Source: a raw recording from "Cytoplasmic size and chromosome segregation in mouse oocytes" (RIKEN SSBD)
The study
The authors halve or double the cytoplasm of mouse oocytes, film them with controls through meiosis I, and ask whether cytoplasmic size affects the acentrosomal spindle and chromosome segregation.

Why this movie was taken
It is one of many similar recordings, collected to compare oocytes of different cytoplasmic size. The file name suggests Figure 1C, but whether this oocyte is halved, doubled or control was not recorded, and the meaning of "L26" is not given. Left panel: fluorescence, a maximum projection of 11 planes 4 µm apart; green (EGFP) is probably spindle microtubules and magenta (mCherry) probably chromosomes, both inferred because the archive names no markers. Right panel: transmitted light, middle plane only. 0.119 µm per pixel, field 53 µm, so only part of the cell may be in view. 199 frames, about 5.04 min apart, 0 to 998.3 min; the stage at the first frame is not recorded. Whole-field jumps are probably the microscope re-centring. Smoothed, gamma 0.8, one fixed contrast per channel; a weak channel can show mostly background. Bleaching is uncorrected. 16 frames are missing and black. The movie may be uneventful.

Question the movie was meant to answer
How do the spindle and chromosomes in this oocyte change over the recording, and when?

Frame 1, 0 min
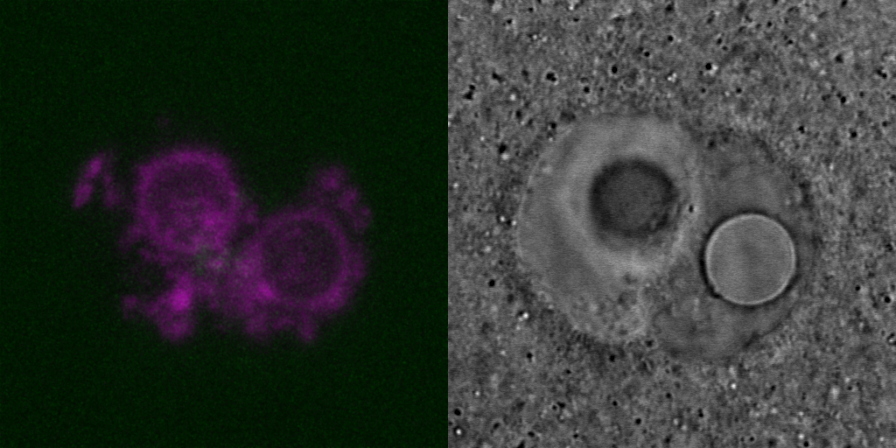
This oocyte is still in meiotic prophase I, before nuclear envelope breakdown. Unexpectedly, it appears to hold two germinal vesicles pressed together; sister recordings of this study show one. In transmitted light each is a smooth, granule-free nucleus, roughly 20–22 by 27 µm and flattened against its neighbour, with one large, round nucleolus 10–11 µm wide. The two nucleoli differ in tone, probably because they lie at different focal depths. Granular cytoplasm fills the rest of the field with no cell border visible between the nuclei, so they probably share one cytoplasm. Fusion of two oocytes would explain this, but the condition is unrecorded.

The probable chromosome marker rings both nucleoli, with clumps extending into the nucleoplasm. This resembles the "surrounded nucleolus" chromatin known from fully grown, meiotically competent oocytes. The probable microtubule marker shows only a faint haze near the nuclear contact, and no spindle.

Normally, Cdk1 activation dissolves the envelope, bivalents condense, and many microtubule-organizing centres, rather than centrosomes, build a spindle. The spindle becomes bipolar, aligns the bivalents, moves to the cortex and separates homologues as the polar body forms. The experiment asks how cytoplasmic volume affects this. If two nuclei do share this cell, chromosome number may be doubled too, and the two sets could form one spindle or two.

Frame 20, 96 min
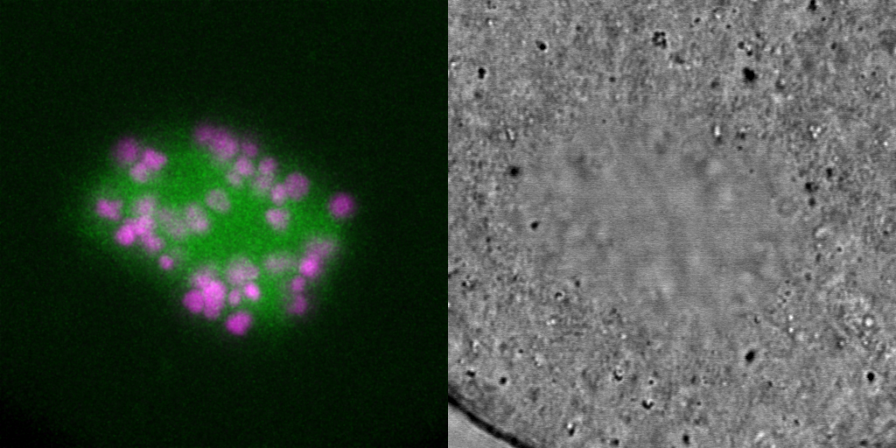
Both germinal vesicles broke down between 20 and 25 min, and their contents are now building one shared spindle. Loss of the two nuclear outlines and intact nucleoli within one frame interval supports a common cytoplasm with one Cdk1 switch, strengthening the fused-oocyte reading.

By 30 min the chromatin has condensed into brighter strands and two collapsed clumps, probably around dissolving nucleoli. The probable microtubule marker first brightens at 30–35 min as a single focus midway between the clumps, where the haze at the nuclear contact had been. It spreads around both chromatin clusters by 40 min and links them in one array, pointed at one end, by 45–55 min; this thickens into a compact mass by 81–96 min. The two chromosome sets thus share microtubules almost from the start. Mouse oocytes carry organizing centres on the nuclear envelope, where they are stretched before breakdown and split further afterwards (PMC4501430), so centres caught between touching nuclei probably seeded the focus, with chromatin adding to it.

At 96 min the mass is roughly 30 by 20 µm, without clear poles. Most chromosomes sit near its rim, as in early prometaphase, when expanding microtubules push bivalents outward. The spots are far too many for one oocyte's 20 bivalents: the same counting gives about 48 from 86 min and 24–26 in recordings with one nucleus. Both are overcounts, but the ratio points to a doubled set.

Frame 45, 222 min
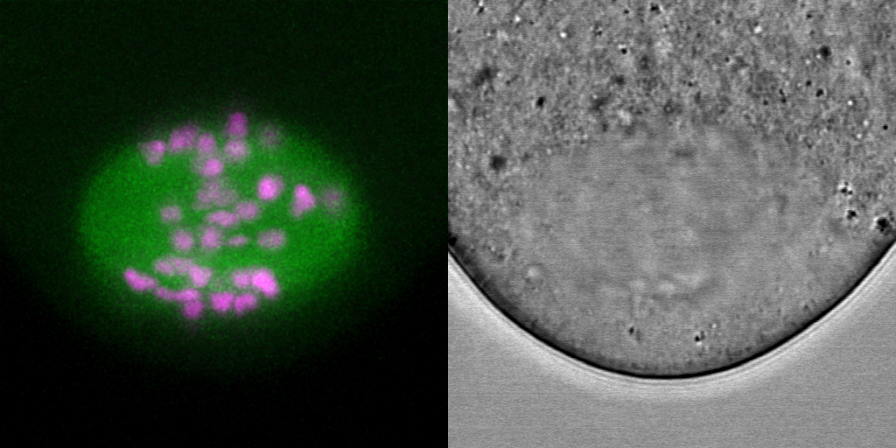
The shared microtubule mass has become a single bipolar-looking spindle, and its bivalents are now gathering toward the equator. It lengthens from about 32 to 34 µm between 131 and 161 min, peaks near 37 µm at 187–207 min, and shortens again to about 34 µm by 222 min. In mouse oocytes the kinesin KIF11 elongates the spherical array into a bipolar one (PMC12457643) and probably does so here. Both ends are broad and rounded, with no focused pole visible.

Chromosome alignment lags behind this shape change. Bivalents remain scattered through 182 min, retreat from the ends from about 202 min, and form a loose central band by 222 min as the spindle shortens, with several stragglers, mainly toward one pole. Congression and kinetochore attachment are probably incomplete, so this is late prometaphase; no homologues are separating. The two nuclear contents have thus formed one spindle rather than two.

The spindle closes on the cell edge, from about 20 µm at 96 min to 8 µm at 136 min, then more slowly to 6 µm by 222 min, lying roughly parallel to the nearby cortex. Actin-based transport, known from other oocytes, could explain the approach. Meanwhile the cortex over it bulges, its radius of curvature falling from about 38 to 24 µm. Chromatin-driven Ran signalling, known to remodel nearby cortical actin, could contribute.

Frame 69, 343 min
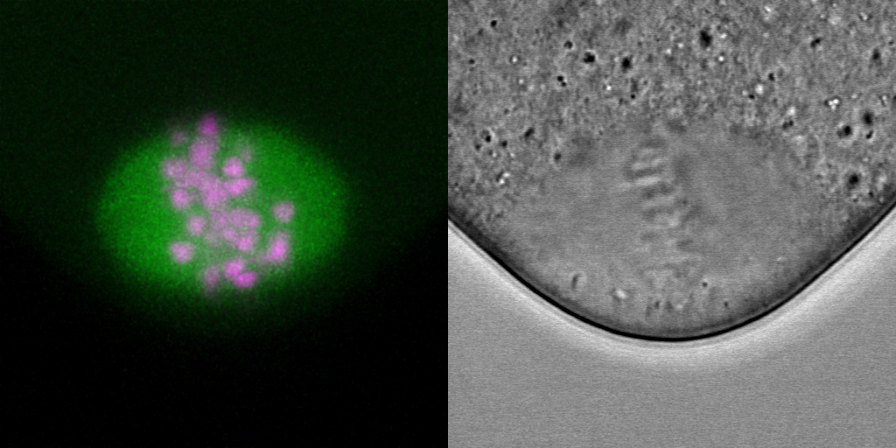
The spindle is pulling its bivalents into a metaphase-like plate whose view keeps changing. The scattered bivalents close into a band by 242 min, which is tightest at about 272–292 min (roughly 10 µm along the spindle axis). In projection it opens abruptly to about 17 µm by 313 min, then narrows to 13–14 µm by 328–343 min, with bodies lying toward both poles. In the middle plane, bivalents form a narrower column of streaks parallel to the axis, which suggests that kinetochores are stretching bioriented bivalents toward opposite poles. That column does not widen when the projected band opens at 313 min, so a tilted plate probably accounts for much of the change. Bodies farthest from the band may still be true stragglers correcting faulty attachments.

The spindle shortens from about 34 to 30 µm by roughly 303 min, then holds, still broad-ended, perhaps as pole-directed and outward forces balance. No homologues separate, so APC/C probably remains restrained.

The spindle edges closer to the membrane, from about 6 to 5 µm, and stays roughly parallel to it. The cortical bulge that had formed by 222 min keeps its tight curve over the spindle while its flanks straighten.

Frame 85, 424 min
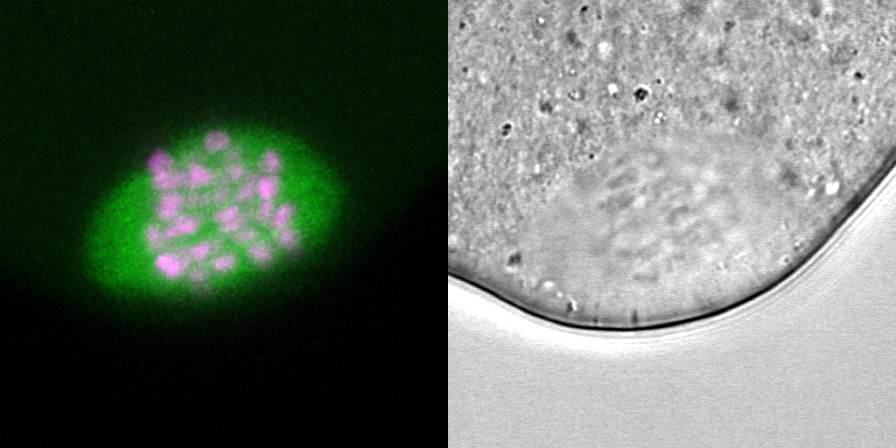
The oocyte holds a well-aligned plate until late in this interval, then begins to spread its chromosomes along the spindle, so this may be the approach to anaphase I, though segregation is not yet clear. At 368–373 min they form an oblique band only about 7–8 µm thick, the tightest so far. The band is still about 10 µm wide at 383 min, jumps to about 15 µm at 388 min, and stays near 14 µm to 413 min.

This step-like change, resembling the one at 313 min, fits a turning plate better than slow homologue separation. A tilt of only about 20° would widen the band this much while shortening the projected spindle by less than 1 µm, and the spindle indeed stays near 30 µm. In the middle plane, the streaks remain mostly narrower than the projected band. Some real loosening cannot be excluded.

The last two frames differ: by 418–424 min the chromosomes span 16–17 µm, the spindle lengthens to about 32 µm, and the middle-plane streaks spread over a broad region. Homologues may therefore be starting to part as APC/C releases cohesin; two sets moving poleward would settle it.

The spindle also narrows and its axis tilts, while the nearby cortical bulge flattens and becomes lopsided. No polar body forms.

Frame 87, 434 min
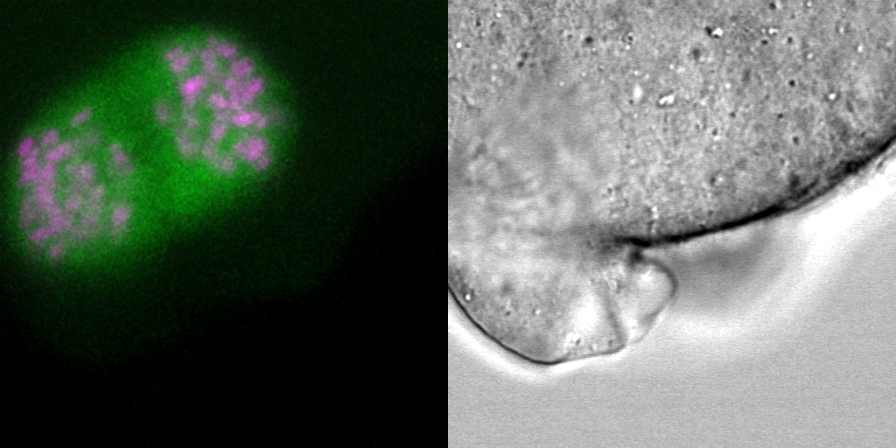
The oocyte enters anaphase I: its homologues separate and two chromosome sets move apart, confirming the approach suspected at 424 min. By 429 min the large bodies have given way to smaller, more numerous ones spanning about 25 µm, while the middle plane already shows two groups. By 434 min the sets are about 20 µm apart centre to centre, with no chromosome visible midway between them. APC/C has probably released separase to cleave arm cohesin, letting kinetochore fibres pull homologues poleward.

The microtubule caps beyond the chromosomes have nearly disappeared, while the midzone between the sets remains rich in microtubules, probably an overlapping central spindle. More than 20 bodies seem visible in the better-resolved set, supporting a doubled chromosome number.

Between 429 and 434 min the smooth cortex folds into a sharp notch beside the midzone, next to a wide lobe with a clear bleb. This is probably an actomyosin furrow starting on one side, triggered by midzone signalling. No polar body has separated yet.

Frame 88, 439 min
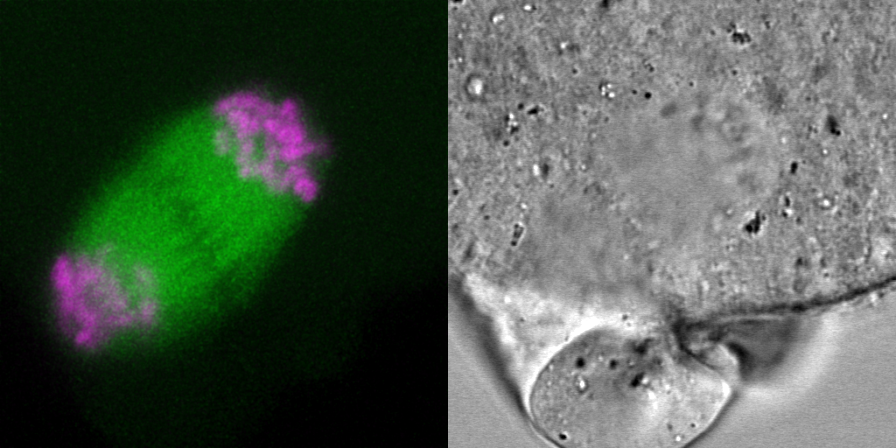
The oocyte drives its two homologue sets rapidly apart while the spindle lengthens and turns. The sets move from about 20 to 27 µm apart, centre to centre, in 5 min. Their outermost chromosomes now span roughly 39 µm, exceeding the 32–33 µm pre-anaphase spindle, so anaphase B elongation probably adds to poleward pulling. Antiparallel sliding in the midzone is a likely motor.

The chromosomes pack into compact masses at the ends of a microtubule-rich barrel, with almost no microtubules beyond them. A few dimmer bodies trail at each set's inner edge, but none remains mid-spindle, so segregation looks largely clean despite the probable doubled number.

The spindle axis swings about 10–15° in projection, leaving one set beside the protruding cortex and the other deeper, as expected before polar body formation. Beside it, the cortex rounds into a granule-containing lobe about 24 µm wide, its neck meeting the notch. Actomyosin pressure and furrowing probably shape this lobe, but no chromosomes clearly occupy it and abscission is not evident.

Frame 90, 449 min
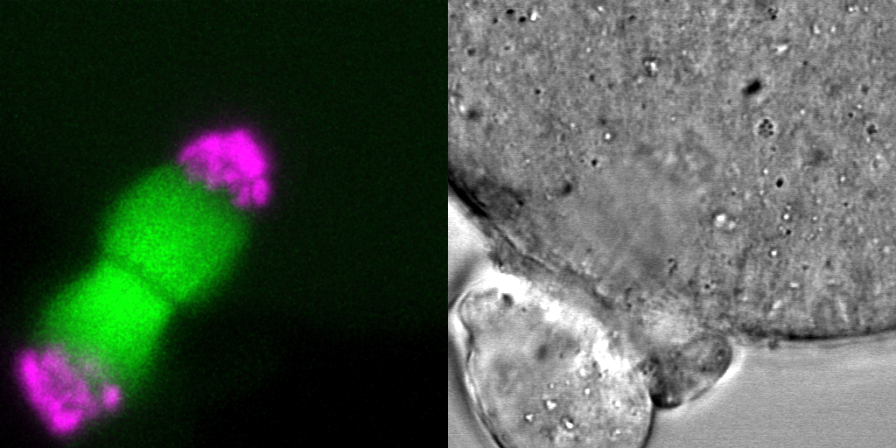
The oocyte is now extruding its first polar body, with cytokinesis pinching the central spindle. The barrel, still about 20 µm wide at 439 min, dents at its middle by 444 min, and by 449 min both flanks draw in to a waist about 10 µm across. This waist coincides with the border between oocyte and lobe, so an actomyosin ring is probably squeezing the microtubules. The outer chromosome set now overlies the large granular lobe, identifying that lobe as the forming polar body; abscission is not evident.

Patchy gaps at the midzone merge into one narrow dark line across the waist. In other cells, densely packed antiparallel overlaps resist antibody staining (PMC6043910); a fluorescent microtubule probe may be kept out in the same way, so this need not be a true break. The microtubule signal brightens, especially on the polar-body side, probably through bundling.

The sets separate more slowly, from about 27 to 33 µm in 10 min, as the axis turns further toward the cortex. The chromosomes compact; one body still trails slightly in the outer set, but none crosses the waist.

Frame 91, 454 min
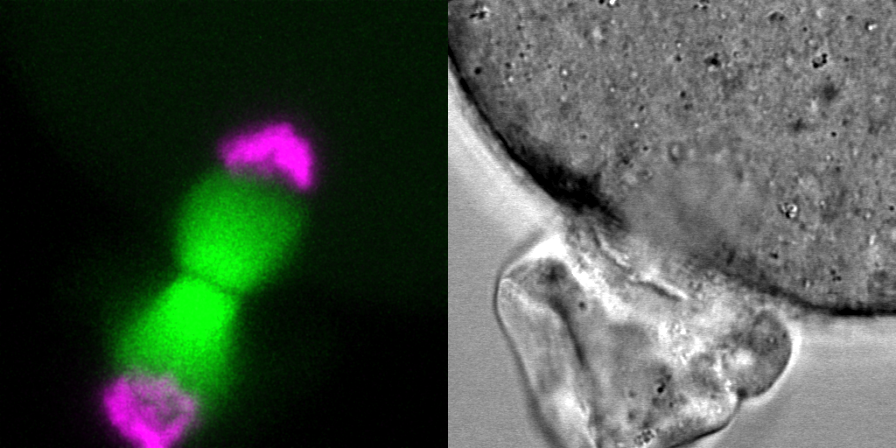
Cytokinesis keeps tightening around the central spindle: the waist shrinks from about 10 to 7 µm in 5 min while the two homologue sets stay roughly 33–34 µm apart. Poleward movement has therefore nearly finished, and the ring is now doing most of the work. Microtubules brighten on both sides of the dark midzone line, most strongly on the polar-body side, as the spindle becomes an hourglass. The squeeze is probably compacting antiparallel bundles into an early midbody, and the line fits crosslinker-packed overlap. Continuous microtubule signal right up to it gives no sign of abscission.

The axis swings about another 10°, ending nearly perpendicular to the local oocyte border, which puts one set firmly in the polar body. That set forms a ring with a paler centre and has absorbed its trailing body; the oocyte's set compacts into a crescent. No chromosome crosses the waist.

The polar-body lobe turns from smooth to angular and creased, with its small side lobe persisting. Uneven cortical contraction is probable.

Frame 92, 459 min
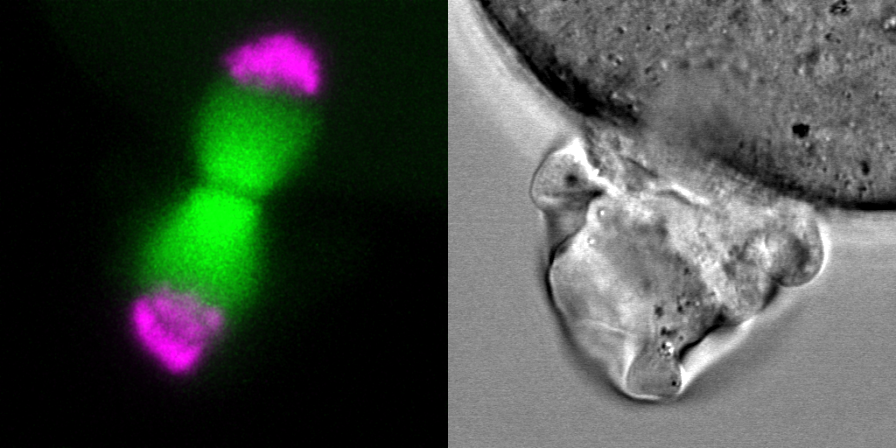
Polar body extrusion is slowing sharply at the level of the spindle: the waist narrows only from about 8 to 7 µm, after losing nearly 3 µm in the previous 5 min, and the homologue sets remain about 33–34 µm apart. Anaphase movement has thus essentially ended, and the contractile ring is advancing far less. The compacted midzone may be resisting the squeeze, though a brief interval cannot establish a lasting stall. Microtubules still fan from both sides of the dark line toward the chromosomes, with the brightest bundles on the polar-body side, so there is no sign of abscission.

The oocyte's chromosome set fills in its inner notch and becomes a smoother cap, while the polar-body set remains cup-like with a paler centre.

The polar-body cortex is more active than the waist. Its creased corner near the neck rounds into a distinct bleb, while the opposite side lobe persists. Uneven actomyosin contraction probably pushes cytoplasm through weaker cortex. The polar body, now fully in view, is roughly 30 µm across, consistent with this large spindle.

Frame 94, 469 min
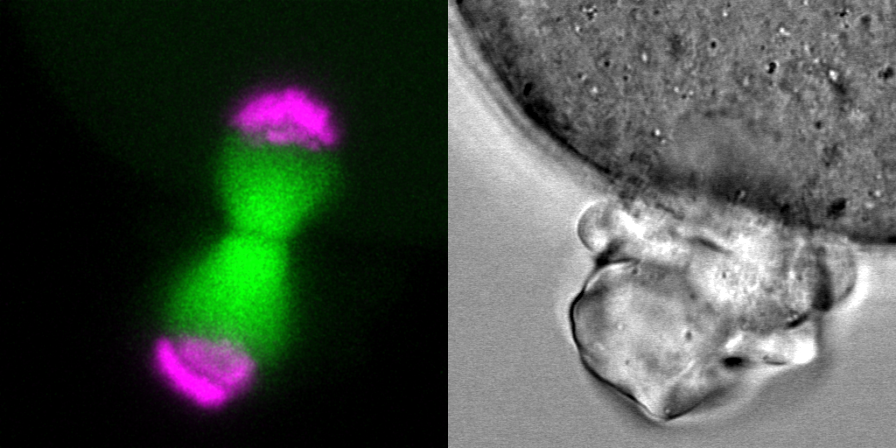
The oocyte still holds its late-anaphase/telophase spindle across the polar-body neck, and the ring gains little ground: the waist narrows at most from about 7–8 to 6–7 µm, close to measurement error. This supports a compacted midzone that resists the squeeze. The dark midzone line persists, with microtubules running up to it from both sides, so abscission is still not evident.

The homologue sets edge closer, from about 33 to 31.5 µm over 10 min. Elongating forces may be easing as midzone sliding ends, but a tilting axis would shorten the projection in the same way.

Both sets now look like shallow cups, with bright outer rims and dimmer inner faces. The oocyte's set broadens and its inner edge hollows again, so the smoothing at 459 min was transient. Probably the chromosomes lie in bowl-shaped plates seen obliquely.

The polar-body cortex stays the most dynamic part: the bleb at its tip disappears, the side bleb by the neck shrinks, and new folds form elsewhere. Uneven actomyosin contraction probably continues.

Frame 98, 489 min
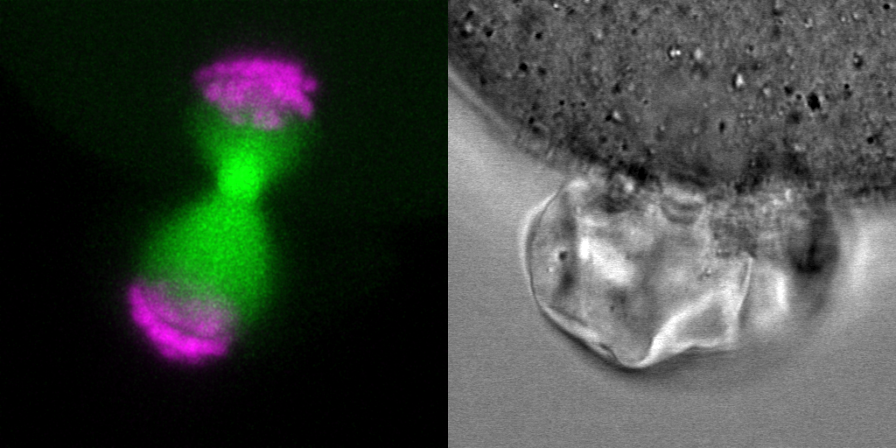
The oocyte is moving out of anaphase: cytokinesis creeps forward while the old spindle is remodelled. The waist narrows from about 6–7 to 5 µm over 20 min, so the resistance suspected earlier is slowing the ring rather than stopping it. The brightest microtubules shift from the polar-body side into a compact knot on the oocyte side of the midzone. The dark line there has almost faded, perhaps as overlapping bundles compact into a midbody; microtubules remain continuous, without evident abscission.

The homologue sets approach further, from about 32 to 29 µm. This continuing trend favours real spindle shortening, although axis tilt remains possible. The oocyte's set widens from about 13 to 15 µm and loosens into knobbly bodies, while microtubules between it and the knot thin. Probably the chromosomes are losing their anaphase packing before meiosis II; no second spindle is visible.

The polar body's cortex becomes rounder, losing its angular outline and the side bleb by the neck, so blebbing is probably easing locally.

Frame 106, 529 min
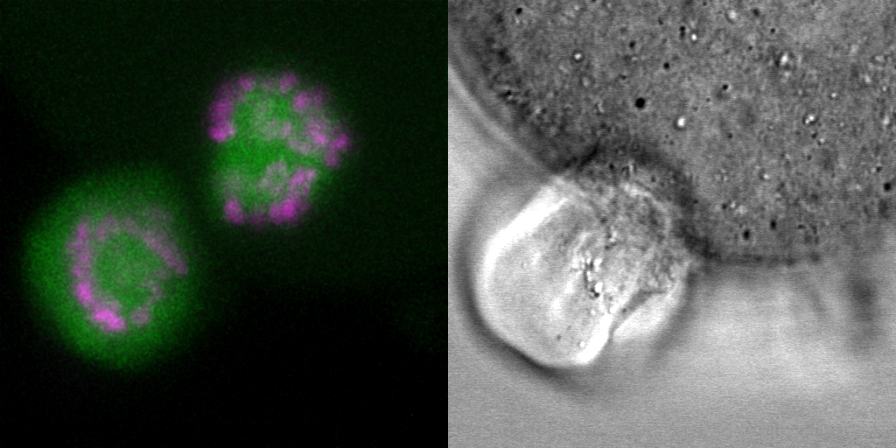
The oocyte dismantles the last of its anaphase spindle and starts building a meiosis II spindle around the chromosomes it kept. The microtubule waist, about 5 µm wide at 489 min, narrows to about 3 µm by 504 min, thins to a tapering tip by 509 min and to a faint thread by 514 min; by 529 min no microtubule link remains. The earlier resistance has therefore given way, though membrane abscission itself is not resolved.

The oocyte's packed chromosomes loosen into separate bodies by 504–509 min around a weakly labelled core. By 529 min that core has brightened into a microtubule ball 16–18 µm across, with most bodies at its rim, much as in early meiosis I. They stay condensed, with no nucleus visible, as expected when Cdk1 rises again without interphase. The ball has a dim cleft but no clear poles, so its future axis is uncertain.

The polar body differs: its microtubule signal spreads into a diffuse haze, probably through depolymerization, while its chromosomes open into a ring about 14 µm wide and its cortex rounds up to about 25 µm across.

The side lobe beside the polar body becomes a separate-looking sphere of roughly 9 µm by 509–514 min and then moves away. It carries only faint cytoplasmic signal and no chromosomes, so cortical contraction has probably pinched off an anucleate fragment.

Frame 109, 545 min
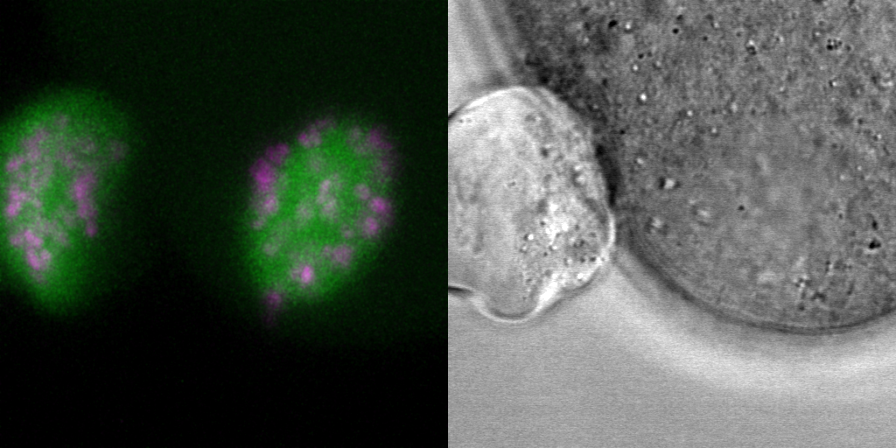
The oocyte is enlarging its new meiosis II microtubule mass and beginning to give it an axis. The 16–18 µm ball is now an oval about 24 by 15 µm, and its dim cleft has filled in. Probably chromatin-driven nucleation and motor sorting are elongating the array, although a turned ball could change its outline too. Both ends remain broad, with no focused poles. Condensed chromosomes lie scattered around the rim and across the surface without an equatorial band, so this is early prometaphase II. One dim body sits just outside the end nearest the cortex, perhaps not yet captured. In the middle plane, a smoother, granule-poor zone in the cytoplasm matches the spindle area.

The polar body builds no comparable spindle: its microtubule signal stays diffuse while its chromosome ring breaks into clumps spread over about 19 µm. Its smaller cytoplasm may simply organize microtubules less well. It has shifted along the oocyte surface relative to the new spindle, and no microtubules bridge the two cells, as expected after separation.

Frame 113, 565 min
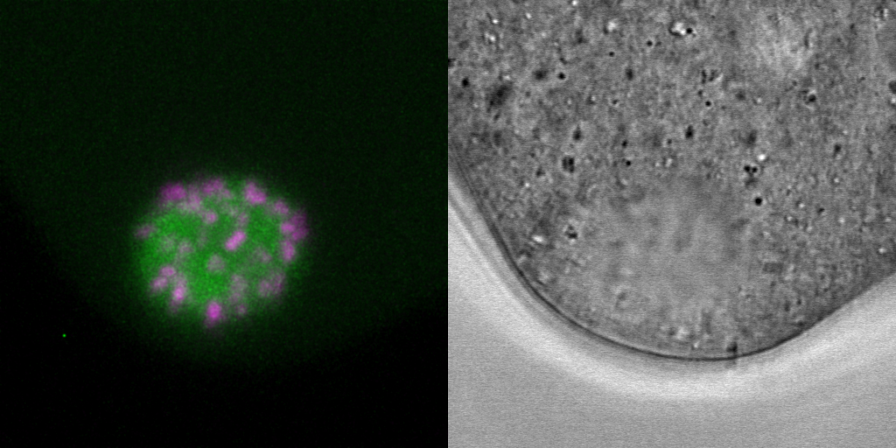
The oocyte has not kept the axis its meiosis II spindle seemed to be gaining. The oval microtubule mass, about 24 by 15 µm at 545 min, rounds progressively from 555 min and by 565 min is a near-sphere about 20 by 17 µm. This weakens my earlier reading of a forming axis. Either bipolar sorting is not yet locked in, with inward and outward motor forces still unbalanced, or the axis has turned toward the viewer, which projection would hide.

The chromosomes remain condensed and individually separate, around the rim and across the face, without a plate or focused poles, so this is still prometaphase II. The body just outside the cortical end brightens at 550 min and sits at the microtubule rim by 555–560 min, suggesting it has been captured. More than 20 bodies again seem visible, consistent with a doubled set.

The spindle stays near the cortex. The polar body moves another 6–8 µm away from it between 545 and 555 min, before leaving the field, probably by sliding along the surface or by oocyte rotation.

